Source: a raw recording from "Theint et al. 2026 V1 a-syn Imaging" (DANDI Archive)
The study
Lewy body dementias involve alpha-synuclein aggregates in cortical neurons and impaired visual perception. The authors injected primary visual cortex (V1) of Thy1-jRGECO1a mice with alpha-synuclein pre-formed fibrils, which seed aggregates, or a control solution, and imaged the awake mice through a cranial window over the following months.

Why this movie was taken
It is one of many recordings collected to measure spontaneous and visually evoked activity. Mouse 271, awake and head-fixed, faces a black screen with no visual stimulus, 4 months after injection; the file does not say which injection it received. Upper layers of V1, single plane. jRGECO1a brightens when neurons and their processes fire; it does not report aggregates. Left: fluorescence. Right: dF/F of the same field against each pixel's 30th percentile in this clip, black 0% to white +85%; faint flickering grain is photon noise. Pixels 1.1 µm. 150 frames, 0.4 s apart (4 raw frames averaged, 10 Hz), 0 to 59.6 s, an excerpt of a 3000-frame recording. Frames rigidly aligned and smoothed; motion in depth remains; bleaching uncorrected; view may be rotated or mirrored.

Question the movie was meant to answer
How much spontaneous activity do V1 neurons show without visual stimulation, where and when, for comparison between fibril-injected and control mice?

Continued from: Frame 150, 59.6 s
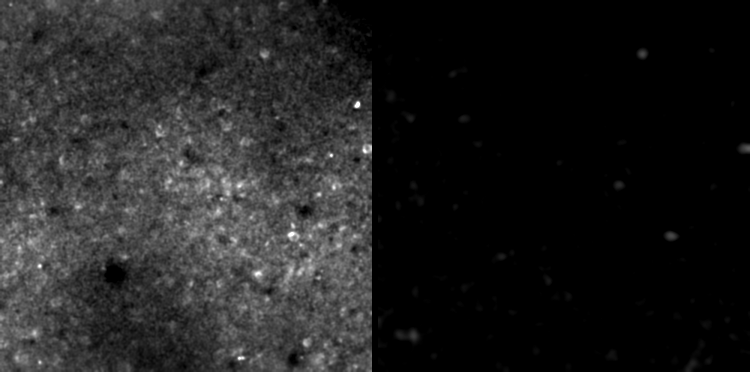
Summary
Pyramidal neurons in upper V1 generate activity without visual input, through recurrent circuits, thalamic input and arousal. Spikes admit calcium, jRGECO1a brightens, and pumps and exchangers then clear the calcium.

Over this minute, strong activity was sparse and passed between neurons. About a dozen scattered somata were raised at 0 s. One upper-right cell fired in separate bursts, the strongest at 6.4 s, and about ten cells were active at 10.4 s. A quiet stretch from about 14.8 to 18.0 s was broken only by a local pair in the lower-right corner at 16.8 s; sparse firing and a near-synchronous burst of three central neurons at 20.4 s followed. Broad neuropil rises at 6.4, 11.6, 34.0 and 38.4 s, with weaker ones at 50.4 to 51.6 s, alternated with lulls around 16.8, 27.2, 32.0, 37.2 and 46.8 s. Mean fluorescence rose by about a quarter from 37.2 to 38.4 s. By 59.6 s only faint somata remained.

These swings probably reflect calcium in dendrites and axons. Unresponsive bright spots and vessel gaps kept their contrast while the neuropil fell, which argues against a change of focus or excitation. The rapid losses fit the indicator, whose signal halves in 0.11 to 0.18 s in V1 of Thy1-jRGECO1a mice [PMC6181368]. Fluctuating shared drive is the likely cause, but its source was not recorded.

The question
The movie answers partly. V1 neurons clearly fire spontaneously: from none to about fourteen somata stand at least 25% above the neuropil at once, typically four, scattered across the field, with the leading cells changing within seconds. The frames at 0, 10.4, 12.4, 20.4 and 39.2 s show this best, with lulls at 17.2, 37.2 and 46.8 s.

Relative activity can be compared within this clip, but spike rates cannot: 0.4 s averaging hides single spikes and most of a short burst's decay, and silent neurons are hard to count. Small depth movements of single cells cannot be excluded. Another recording of this mouse and two from other mice, also of undisclosed treatment, show similar field-wide swings, so these are not special to this clip. One minute from one mouse of unknown treatment, without an identified control, cannot show whether fibrils change activity.

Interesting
1. Neighbouring neurons do not fire in strict turn. Handovers occur (35.2 to 35.6 s at the lower right, 52.8 to 54.4 s beside the vessel), but touching cells also fire together (16.8 s), and across the clip nearby somata are weakly correlated at zero lag, more than distant ones. Leaked neuropil signal could add to this. Confidence is moderate. Neuropil-corrected correlations over all 3000 frames would test it.

2. Strong somatic bursts can occur while neuropil is low (12.4, 16.8, 33.2, 36.4 s), although more somata are active when neuropil is high. A few cells may therefore fire without widespread local input. Confidence is moderate. Recording running, pupil and face movement would show what accompanies the broad swings; in darkness, running had little overall effect on V1 pyramidal cells [PMC5946730].

3. Small, intensely bright spots, one near the upper right edge, persist from 0 to 59.6 s with little dF/F. They could be indicator in lysosomes, known for jRGECO1a [PMC4846379] including Thy1 lines [PMC6181368], or autofluorescent lipofuscin. Persistence is clear, identity a guess. Spectral imaging and LAMP1 staining would separate these; phospho-synuclein staining would show any link to aggregates.

